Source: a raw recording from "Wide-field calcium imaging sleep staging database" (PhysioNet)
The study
A collection of GCaMP recordings from 12 mice at 16.81 Hz, divided into 10 s epochs that the authors scored as wake, NREM sleep, REM sleep or artefact. It is a sleep-staging resource.

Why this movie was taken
It is one recording of many, from mouse Ms12, and was not chosen for what it shows. The minute was picked to include a change of state if there was one; all six 10 s epochs are scored awake. It is a single view of the whole dorsal cortex, front apparently up, black outside the brain. Grey reports the processed GCaMP (calcium) signal: mid-grey is baseline, white +1.6%, black -1.6%, with one contrast for the whole movie. No stimulus, treatment or detailed genotype is given. It runs from 0 to 60 s in 504 frames (about 0.12 s each), each the mean of 2 recorded frames. Images are enlarged 4-fold; scale not recorded. Single cells are not resolved. The whole-brain mean appears to have been removed, so shared slow waves are hidden and regions can look opposed.

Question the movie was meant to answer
How does the calcium signal vary across the dorsal cortex and over time during this minute, and does its pattern change between scored epochs?

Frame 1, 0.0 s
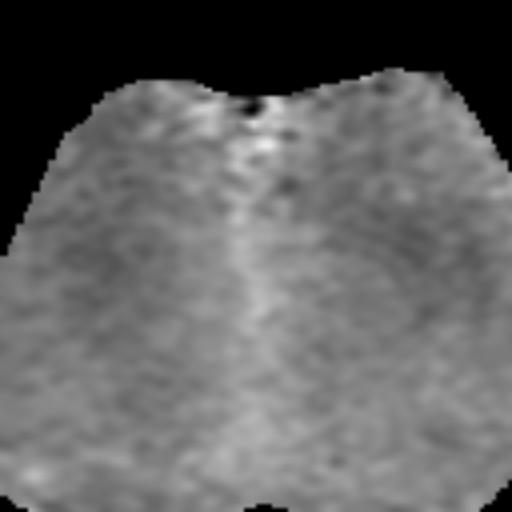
The mouse's dorsal cortex is seen here as two hemispheres joined by callosal axons. Motor areas lie at the front, somatosensory areas laterally, retrosplenial cortex along the posterior midline and visual areas behind. When neurons spike, calcium enters through voltage-gated channels, binds GCaMP and raises its fluorescence. Each patch therefore pools many cell bodies, dendrites and axons, smoothed over a few tenths of a second or more by calcium and indicator kinetics. In other work, NREM cortex alternates between shared active and silent states, whereas wakefulness brings in ascending neuromodulators and produces weaker, more regional activity tied to movement and sensation. The recording asks how these regions vary over a minute, all of it scored awake.

At this moment the cortex sits close to baseline, with no area strongly engaged. Lateral territories, probably somatosensory, are slightly below the brain average in both hemispheres, while medial cortex is slightly above it, back to the retrosplenial region. That rough symmetry fits bilaterally coupled networks, but with the whole-brain mean removed, "below" means only less active than the rest. The sharp speckle at the frontal midline is finer than regional activity and probably reflects large vessels or slight brain motion. One frame cannot confirm wakefulness.

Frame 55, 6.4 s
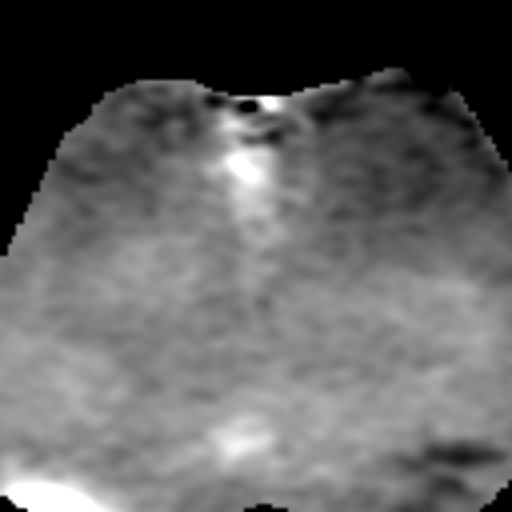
For about five seconds the awake cortex holds a weak, nearly steady pattern: the midline over retrosplenial cortex and the sagittal sinus stays about 0.2-0.5% above the brain average, while paired central territories, probably somatosensory, mostly stay 0.1-0.45% below it. Opposed cingulate-retrosplenial and somatosensory networks could produce this, but so could slow signal from the sinus. Paired frontal patches, probably motor, rise slightly at about 3 s, and paired posterolateral patches, probably visual or association cortex, by 5.4 s. Callosal links and shared thalamic or neuromodulatory input could produce the pairing.

From 5.8 s the pattern changes. Frontolateral cortex, probably motor and orofacial, falls steadily on both sides to 0.6-0.8% below average by 6.4 s, while posterolateral cortex and one hemisphere's central somatosensory patch rise. A smooth fall lasting over half a second suits falling calcium better than a jolt, so movement may already be redistributing activity, though no behaviour is shown. The signals at the midline and back edge are probably not neuronal: they follow large venous sinuses, and the posterior corners take opposite signs from about 6.0 s, suggesting brain displacement or blood-volume change.

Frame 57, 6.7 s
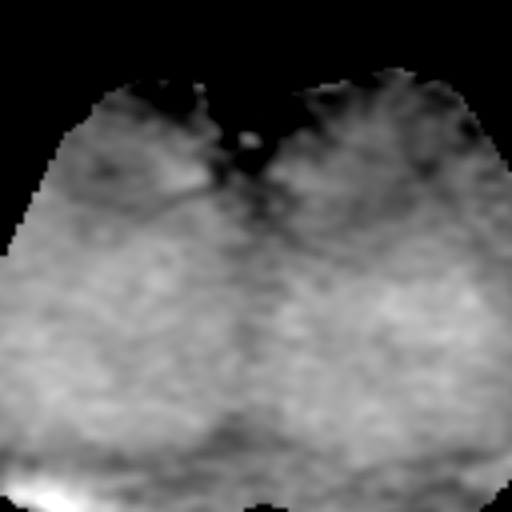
The brain has probably shifted under the skull during a brief movement, together with a pulse of venous blood volume, and this outweighs any neuronal change. At 6.6 s the whole superior sagittal sinus surges, most strongly at its frontal end and at the confluence of sinuses. About 0.12 s later the frontal midline falls to the bottom of the range and the confluence drops slightly below its surroundings. In other work GCaMP6f follows activity only up to about 2-4 Hz (PMC5648115), so neurons falling silent could hardly cause so large a reversal. Fine dark lines now branching from the frontal midline resemble displaced vessels.

Most cortex behind the frontal areas dips during the surge and rises after it, in both hemispheres. Mean removal turns any large venous swing into an opposite change everywhere else, and here it can account for roughly half of this dip and rise. The dip is therefore no evidence against sensory recruitment, and the rest of the rise could be arousal, movement-related activity or displacement. Frontolateral cortex stays about 0.5-0.6% low through both venous phases, so its fall has a separate cause.

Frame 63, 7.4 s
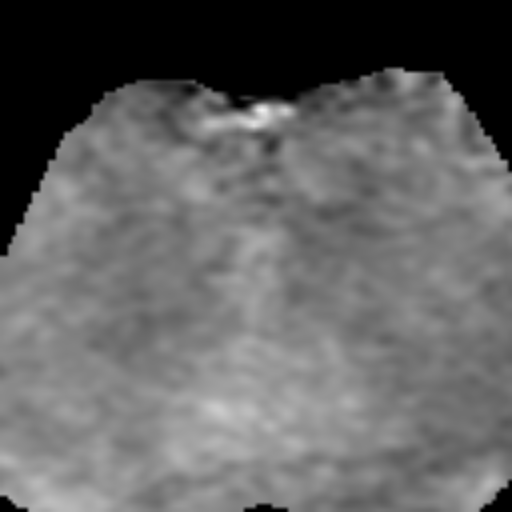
Two parts of the disturbance now separate. The brain and its veins keep jolting: the frontal midline rebounds into a surge within about 0.12 s, then shrinks to fine mixed signals near the large vessels, and at 7.2 s it dips together with the venous confluence, which recovers by the next frame. Such paired, rapid reversals fit tissue displacement or a venous volume pulse better than spiking.

Frontolateral cortex recovers much more slowly. Its low fades on both sides from about 0.5-0.6% at 6.7 s to about 0.1% by 7.4 s, unbroken by the venous reversals. Gradual recovery of reduced motor or orofacial activity, reported through GCaMP, would look like this, although slow change in local blood absorption remains possible.

The cortex behind the frontal areas loses its widespread rise within one step, and brightens weakly again when the veins dip at 7.2 s, supporting mean removal as a large part of that rise. By 7.4 s a weak medial elevation, strongest over retrosplenial cortex, stands against slightly lower lateral, probably somatosensory, territory. It resembles the opening pattern, but residual signal from the sagittal sinus could contribute.

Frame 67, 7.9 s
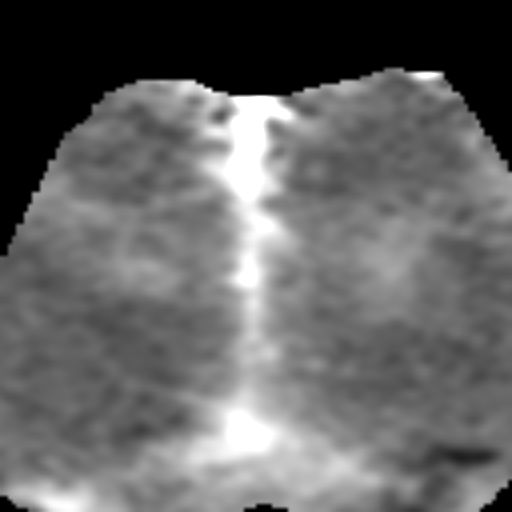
The mouse is probably still moving, and a new disturbance now involves the large veins along the whole midline. The frontal midline drops sharply at 7.5 s and surges about 0.12 s later, when a narrow line also rises along the path of the superior sagittal sinus to the venous confluence. The frontal part fades and surges again, while the rest of the line strengthens through 7.9 s. A line this narrow and continuous, crossing several cortical areas, fits blood-volume change or displacement in the sinus better than retrosplenial spiking. In other work, body-muscle contraction raises venous pressure and shifts the brain.

Away from the veins, paired central patches, probably somatosensory, emerge weakly by 7.8 s and become clearer at 7.9 s, while surrounding cortex falls. Mean removal could lower the surroundings but would not by itself create matched patches, so sensory feedback from movement becomes plausible again.

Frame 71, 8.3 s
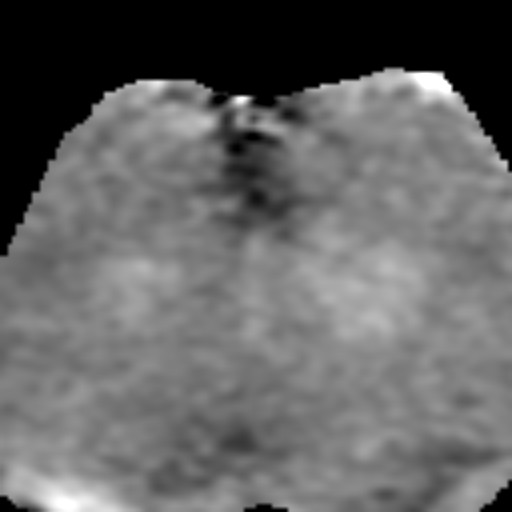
Paired central territories, probably limb or trunk somatosensory cortex, are now the best candidates for real neuronal activity, most likely driven by sensory feedback or motor signals during movement. The two patches stay above their surroundings from 7.9 to 8.3 s, while the venous signal between them collapses and reverses. The line over the sagittal sinus fades by 8.1 s. About 0.12 s later the frontal midline drops sharply and the site of the venous confluence falls slightly below its surroundings, then the frontal loss begins to ease.

Patches that outlast this reversal are hard to explain by the same displacement or venous pulse, and their persistence fits GCaMP's slow decay. Mean removal probably adds to their brightness at 8.2 s, when the cortex generally lifts, but not to their contrast with neighbouring cortex. By 8.3 s one patch has weakened while its partner remains broader, so the hemispheres are coupled but not identical. No behaviour is shown to confirm movement.

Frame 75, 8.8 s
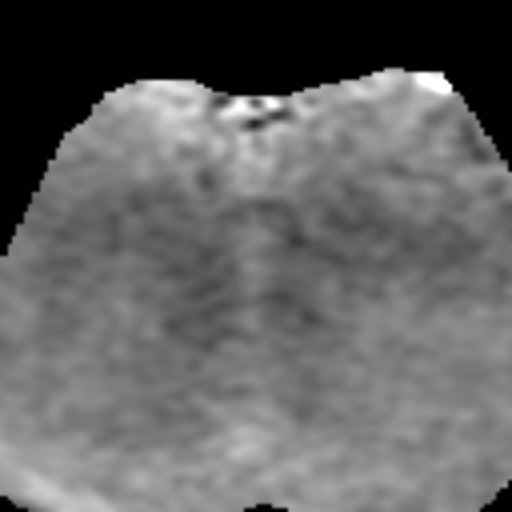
The paired central patches fade over about 0.4 s, as expected if somatosensory neurons stop firing and GCaMP slowly releases its calcium. They are weak by 8.5 s, one outlasts the other to 8.6 s, and only a vague trace remains at 8.7 s. This gradual loss supports reading them as neuronal.

The veins cycle again and faster: the frontal loss is largely gone by 8.6 s, when the line over the sagittal sinus and the site of the confluence brighten within one step. Fine stripes near the frontal vessels at 8.7 s suggest the brain is still moving.

From 8.6 to 8.8 s, cortex medial and anterior to the former patches, probably motor and limb somatosensory, sinks below average in both hemispheres, while frontal and posterior cortex stand higher. This could be reduced firing, or incompletely corrected absorption by blood arriving after the activity. Mean removal could also deepen it as the frontal loss disappears.

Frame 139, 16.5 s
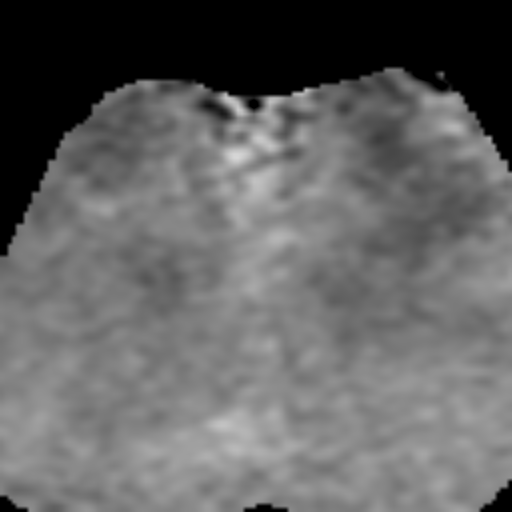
The cortex passes from the movement's aftermath into a series of exchanges between central and frontolateral areas. The fall across central motor and somatosensory cortex eases by about 10 s. Meanwhile the posterior midline climbs, stays about 1% high from 9.3 to 10.3 s and decays to near baseline by 12.2 s, before returning only in short pulses, for example at 12.6, 14.0 and 14.3 s. In other work, cingulate and retrosplenial areas rise together in a default-mode-like network, but here the frontal midline is often low while the posterior site is high, and the compact posterior peak with its vein-like branches fits the venous confluence at least as well.

Frontolateral cortex, probably orofacial and motor, rises mainly in one hemisphere at 11.7-12.0 s. At 13.2-13.7 s frontal and far-lateral patches stand high on both sides while paired central territories, probably somatosensory, sink up to 0.6% below average, more in one hemisphere. The pattern then turns: frontolateral cortex is low at 14.3 and again at 16.5 s. A change of behaviour, such as from limb use to whisking or licking, could shift drive this way, though none is recorded. The exchanges last several tenths of a second, as GCaMP would report. Nothing distinctive marks the 10 s boundary between wake epochs.

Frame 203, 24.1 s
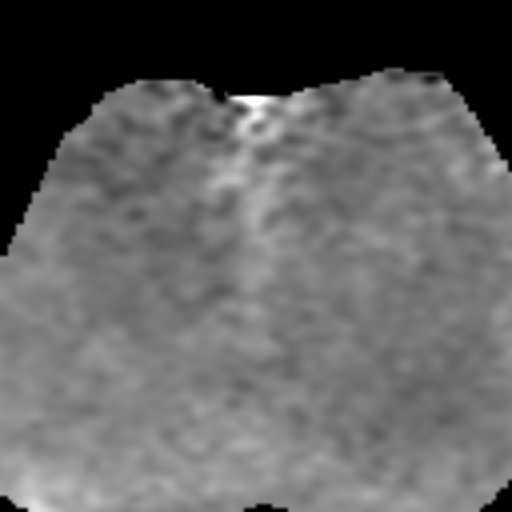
Central somatosensory cortex is recruited twice, unequally at first. Paired patches, probably limb or trunk areas, rise from 21.2 s, peak at 21.6-21.7 s, with one at about 0.6% and its partner at about 0.25%, and fade by 22.3 s. The frontal midline drops most at 21.5 s, but is already recovering and the venous confluence is raised when the patches peak. Mean removal can then add under 0.1%, so the patches are probably neuronal, driven by sensory feedback or motor signals. Medial central cortex dips below average at 22.3-22.7 s, as it did near 8.8 s, while the frontal midline and confluence rise. A second, broader rise then spans central cortex on both sides of the midline at 23.3-23.4 s and fades by about 23.9 s.

Earlier, at 17.8 s, the frontal midline and confluence pulse together. The confluence peaks at 1.2% with an oblique extension, and within about 0.24 s the frontal midline falls below average. A pulse this brief fits a venous volume change or brain displacement better than activity in a default-mode-like network.

By 24.1 s these patterns are weak. Nothing distinctive marks the 20 s boundary between wake epochs.

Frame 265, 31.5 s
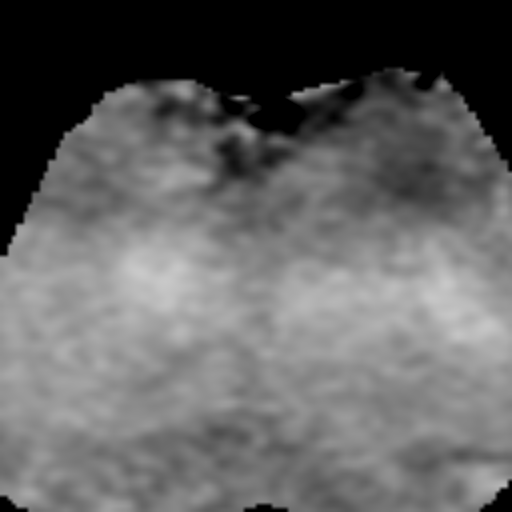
Somatosensory cortex is active once without a venous drop, and then again as a new movement bout begins. From 24.6 to 25.9 s one hemisphere's central patch, probably limb or trunk cortex, stands about 0.2-0.6% high, and its partner joins weakly at 25.4 s. No deep venous loss accompanies its peak; the venous confluence is already raised and climbs further, so mean removal adds under 0.1%. A local signal lasting over a second, with its own time course, is among the best evidence here for neuronal firing. It does not require a large movement-like disturbance. A quieter cortex follows, with faintly low central territories by 30.3 s.

At 31.1 s the whole sagittal sinus and confluence drop within about 0.12 s, recover into a frontal surge at 31.4 s, and the frontal midline falls again at 31.5 s. Central and lateral cortex then form a band that is high in both hemispheres, stronger in one. Mean removal could lift the band by about 0.2%, but the stronger peak reaches nearly 0.6%, so sensory feedback or motor drive is plausible. Frontolateral cortex falls mainly in one hemisphere. The bout follows the 30 s boundary by about a second and resembles the mid-epoch disturbance near 6 s, so it fits variation within wakefulness.

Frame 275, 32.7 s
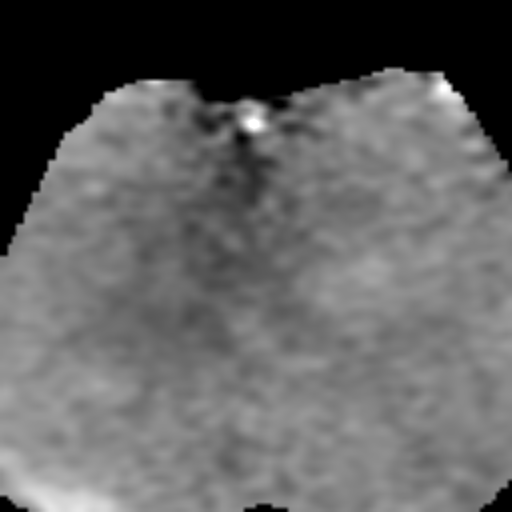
The large dorsal veins probably change blood volume together as the movement bout peaks, while activity in somatosensory cortex fades and changes its balance between hemispheres. Between 31.6 and 31.8 s the signal drops along the whole superior sagittal sinus and at the venous confluence, with oblique branches like tributary veins near the frontal midline. Recovery is slower and uneven: the confluence is still about 0.5% low at 32.4 s and near baseline by 32.7 s, when mainly the frontal end stays disturbed. One sign throughout a connected venous tree, lasting almost a second, fits a volume change better than simple displacement. Its direction is uncertain, because blood correction can invert the signal.

Both somatosensory peaks persist through the deepest venous drop, one more than twice as strong as the other. The stronger fades between 32.1 and 32.4 s, as GCaMP decay would allow, while the weaker patch outlasts it to 32.7 s. Waning mean removal could lower both but not reverse their order. Medial central cortex meanwhile dips, more in the hemisphere that had been more active. Similar dips followed the patches near 8.7 and 22.4 s, so this may be a frequent aftermath, from reduced firing or arriving blood.

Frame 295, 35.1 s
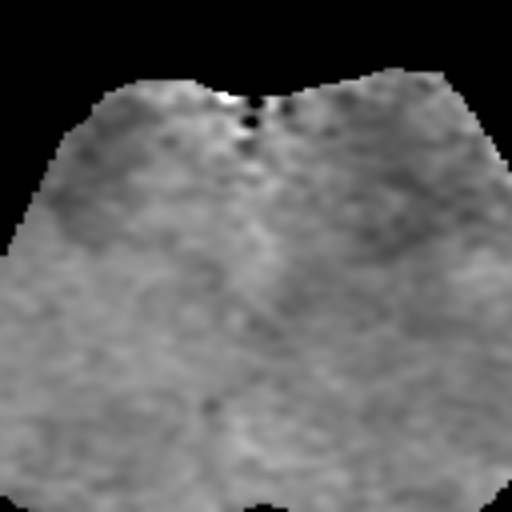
The cortex leaves the movement bout through a dip in paired somatosensory areas that overlaps a short-lived rise along the midline. By 33.0 s the dip seen mainly in one hemisphere involves matched central territories in both, 0.2-0.4% below average until about 33.4 s, supporting the idea of a frequent aftermath. During this dip, from 33.2 s, the frontal midline and posterior midline rise, and at 33.5 s a band stands high from frontal to retrosplenial cortex. It narrows by 33.9 s and is gone by 34.2 s. Opposed default-mode-like and somatosensory activity could produce this, but the band follows the sinus whose signal had just dropped, so a venous rebound is at least as likely.

A second fall crosses central and frontal cortex at 34.6-34.8 s and, by 35.1 s, is concentrated in paired frontolateral territories, probably orofacial motor and sensory areas, while medial frontal cortex recovers. A similar frontolateral low appeared at 12.6 and 16.5 s. Its pairing and recurrence suggest a coupled network becoming less active, though blood absorption remains possible. The frontal vessels still change sign, so motion probably continues.

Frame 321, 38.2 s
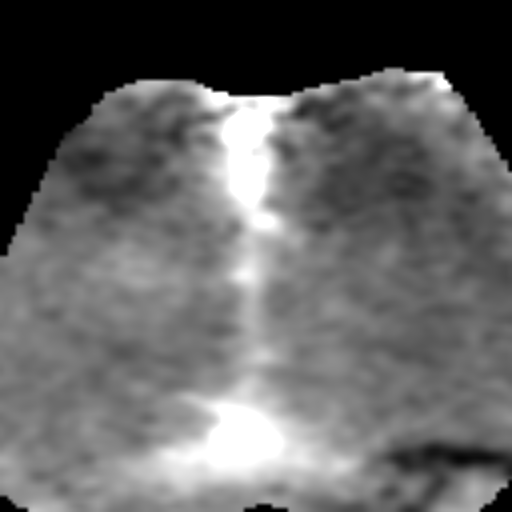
A new movement bout begins with cortical changes and two venous drops, then turns into a surge in the large dorsal veins. The frontolateral low fades by 36.1 s, leaving cortex nearly uniform, then returns in both hemispheres at 36.5 s and deepens to 0.6-0.8% by 38.1 s. Small drops along the sagittal sinus at 37.3 and, more clearly with the venous confluence, at 37.6 s lift central and posterior cortex on both sides, partly through mean removal. Between 37.9 and 38.1 s the whole sinus and confluence jump to the top of the range, the opposite direction to the drop at 31.8 s, with arms along the likely course of the transverse sinuses. A dark vessel-like line near one posterior edge keeps the opposite sign, so displacement also contributes. One posterior corner had brightened since 36.1 s and dims by 38.2 s, perhaps as the brain tilted.

The frontolateral low starts about 1.5 s before this surge, so mean removal cannot have started it; reduced motor or orofacial activity, or local blood absorption, remains possible. Paired central patches, probably somatosensory, emerge at 37.6-37.7 s and are clear at 37.9 s, before the surge; by 38.2 s one clearly outlasts the other, which fits recruitment by movement.

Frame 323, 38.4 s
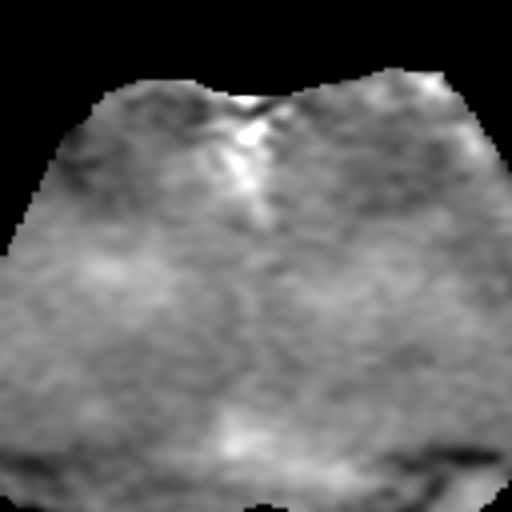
The surge in the large dorsal veins collapses within about 0.24 s, while somatosensory cortex becomes more active. The line over the superior sagittal sinus fades first along its middle, the venous confluence shrinks to a faint remnant, and only the frontal end stays clearly raised. This is faster than the recovery after 31.8 s and fits a brief pressure pulse or the brain moving back. A low, vessel-like line now also appears near the second posterior edge, roughly matching the first, so front-to-back displacement fits better than the tilt I suggested.

Paired central patches, probably limb or trunk somatosensory cortex, strengthen as the veins recover, one compact and its partner broader and fainter. The partner had therefore not simply died away by 38.2 s. Loss of the surge would lift all cortex through mean removal, but the patches also stand out from their neighbours, as sensory feedback from movement could produce. The frontolateral low eases but persists on both sides, so it outlasts most of the surge.

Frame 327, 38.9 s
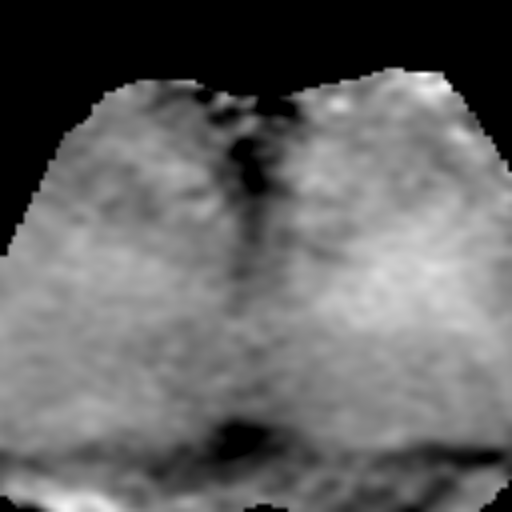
The large dorsal veins swing through a full reversal, probably a volume pulse with brain movement, while somatosensory cortex becomes more active and shifts its balance between hemispheres. The collapse I described at 38.4 s was only a pause: the sagittal sinus and venous confluence surge again at 38.5 s. The frontal edge then falls first, at 38.6 s, and by 38.9 s the frontal midline and confluence reach the floor, with low arms along the likely transverse sinuses. A thin oblique branch from the midline at 38.8 s resembles a tributary vein. The dark line near one posterior edge stays low throughout, so a more sustained displacement probably accompanies the pulse.

The broader somatosensory patch strengthens by 38.6 s, before the deep venous drop, and is dominant by 38.9 s, while its once-compact partner becomes diffuse. Mean removal probably adds to the final brightening and to the easing of the frontolateral low, but cannot explain this asymmetry. Sensory feedback weighted to one side of the body could.

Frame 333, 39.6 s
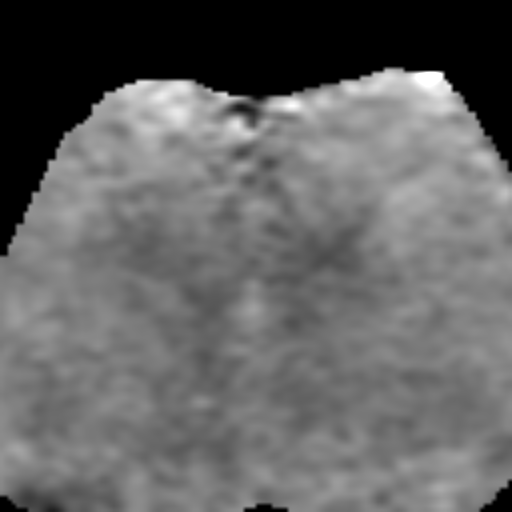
Somatosensory cortex on the dominant side probably stops firing, and its calcium signal falls from about 0.4% to baseline within 0.3-0.4 s, then into a shallow dip. Its patch remains clear at 39.0 and 39.1 s although the sagittal sinus and venous confluence have largely recovered, so mean removal did not create it. It is faint by 39.2 s. By 39.5 s matched territories in and just medial to the former patches fall about 0.3% below average, as they did after the bouts near 8 and 32 s, strengthening the idea of a frequent aftermath. A thin, vessel-like oblique line crosses one of these territories at 39.0 and 39.4 s, so absorption by blood remains a strong alternative to reduced firing.

The frontal veins alternate at almost every step, low at 38.9, 39.1 and 39.4 s and higher between, mostly with little change at the confluence. That is about 4 Hz, within the 3-5 Hz of mouse breathing (PMC5648115), so breathing could drive it; but it lies at the sampling limit and lasts too few cycles to exclude repeated movement or aliased heartbeat. The dark line near the posterior edge disappears by 39.1 s, so the sustained displacement is probably relaxing.

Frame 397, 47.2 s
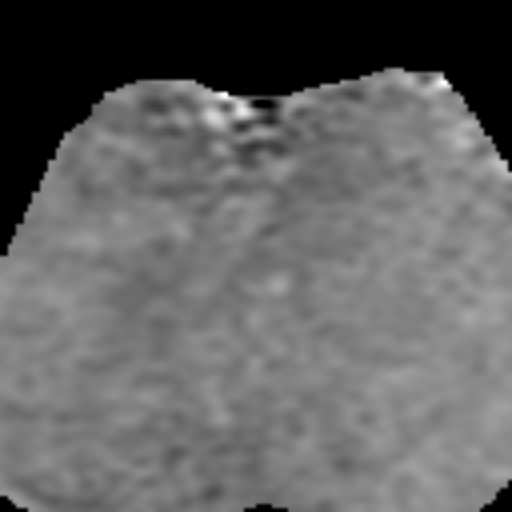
Central and frontolateral cortex swing in opposite directions after the movement bout, then the whole cortex quietens. Paired central territories, probably somatosensory and motor, are low at 39.7-40.0 s and about 0.5% below average at 40.9 s. At 42.3 s the pattern reverses: frontolateral cortex, probably orofacial motor and sensory, falls about 0.4% on both sides while central and posterior cortex stands slightly high. By 43.4 s it has turned again, with central cortex back to about 0.4-0.5% below average and frontolateral cortex 0.4-0.5% above it until about 43.8 s. Each phase builds and fades over half a second or more, so this is not one smooth aftermath of the bout. The veins are quiet during the last two phases, so mean removal of venous signal cannot explain them; shifting thalamic or cortical drive between body and orofacial networks could.

The frontal and posterior midline stay raised together for over a second from 40.0 s, peaking at 40.9 s and leaving a weak trace at 42.1 s. Default-mode-like activity could last this long, but the saturated frontal part probably includes venous signal.

From 44.7 to 47.2 s mainly the frontal vessels remain disturbed, so movement has probably lessened. The 40 s boundary brings no lasting new pattern.

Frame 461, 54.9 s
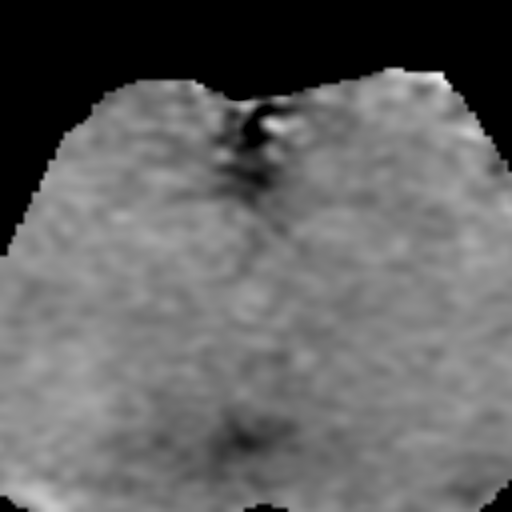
The lull near 45-47 s ends as the mouse probably starts moving again, shifting the brain and then recruiting somatosensory cortex. The venous confluence is slightly low for about a second from 48.1 s. Displacement comes first in the main bout: at 50.7 s one posterior corner brightens and a dark vessel-like line appears near the other back edge. The sagittal sinus and confluence then surge at 50.9 s and reach the floor by 51.2 s, staying low until about 51.5 s, while nearly everything between rises. Mean removal could account for much of that rise, about 0.2% of it, and it leaves no discrete patch. Medial central cortex dips about 0.3% on both sides at 51.7-51.9 s, as after earlier bouts.

The sinus and confluence drop again at 53.4 s. Bands over central cortex, probably somatosensory, follow at 53.6-54.2 s, more extended backward in one hemisphere and stronger near the midline in the other. They outlast the first venous recovery and stay uneven, so sensory feedback or motor drive is likelier than mean removal alone. They are mostly gone by 54.9 s.

At 54.9 s the compact posterior low and an oblique, vessel-like line at the front favour venous volume change. The 51 s disturbance follows the 50 s boundary but resembles earlier bouts within wakefulness.

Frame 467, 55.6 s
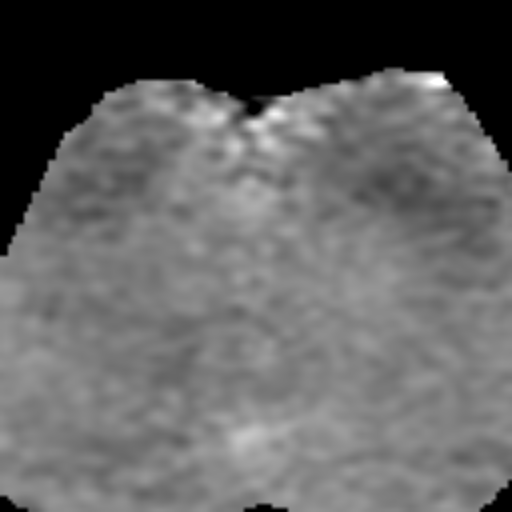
Central and frontolateral cortex move in opposite directions during this wake bout. Medial central territory, probably motor and limb somatosensory cortex, rises from 55.1 s, is broadest at 55.2 s and strongest in one hemisphere, then fades by about 55.5 s, a decay GCaMP could follow. The rise spreads well beyond the sagittal sinus, so brief motor or sensory drive is plausible.

Frontolateral cortex, probably orofacial motor and sensory areas, starts to fall in one hemisphere by 55.0-55.1 s, is low in both by 55.2 s and stays low at 55.6 s. The same pairing appeared near 38 s. Mean removal could link the two changes, but the low outlasts the central rise, so reduced firing or local blood absorption is likelier.

The medial frontal and posterior midline lows ease over about half a second, and both sites are slightly raised by 55.6 s. Refilling or rebound of the venous tree fits this, though a default-mode-like network could contribute. The frontal edge still flickers, so motion probably continues.

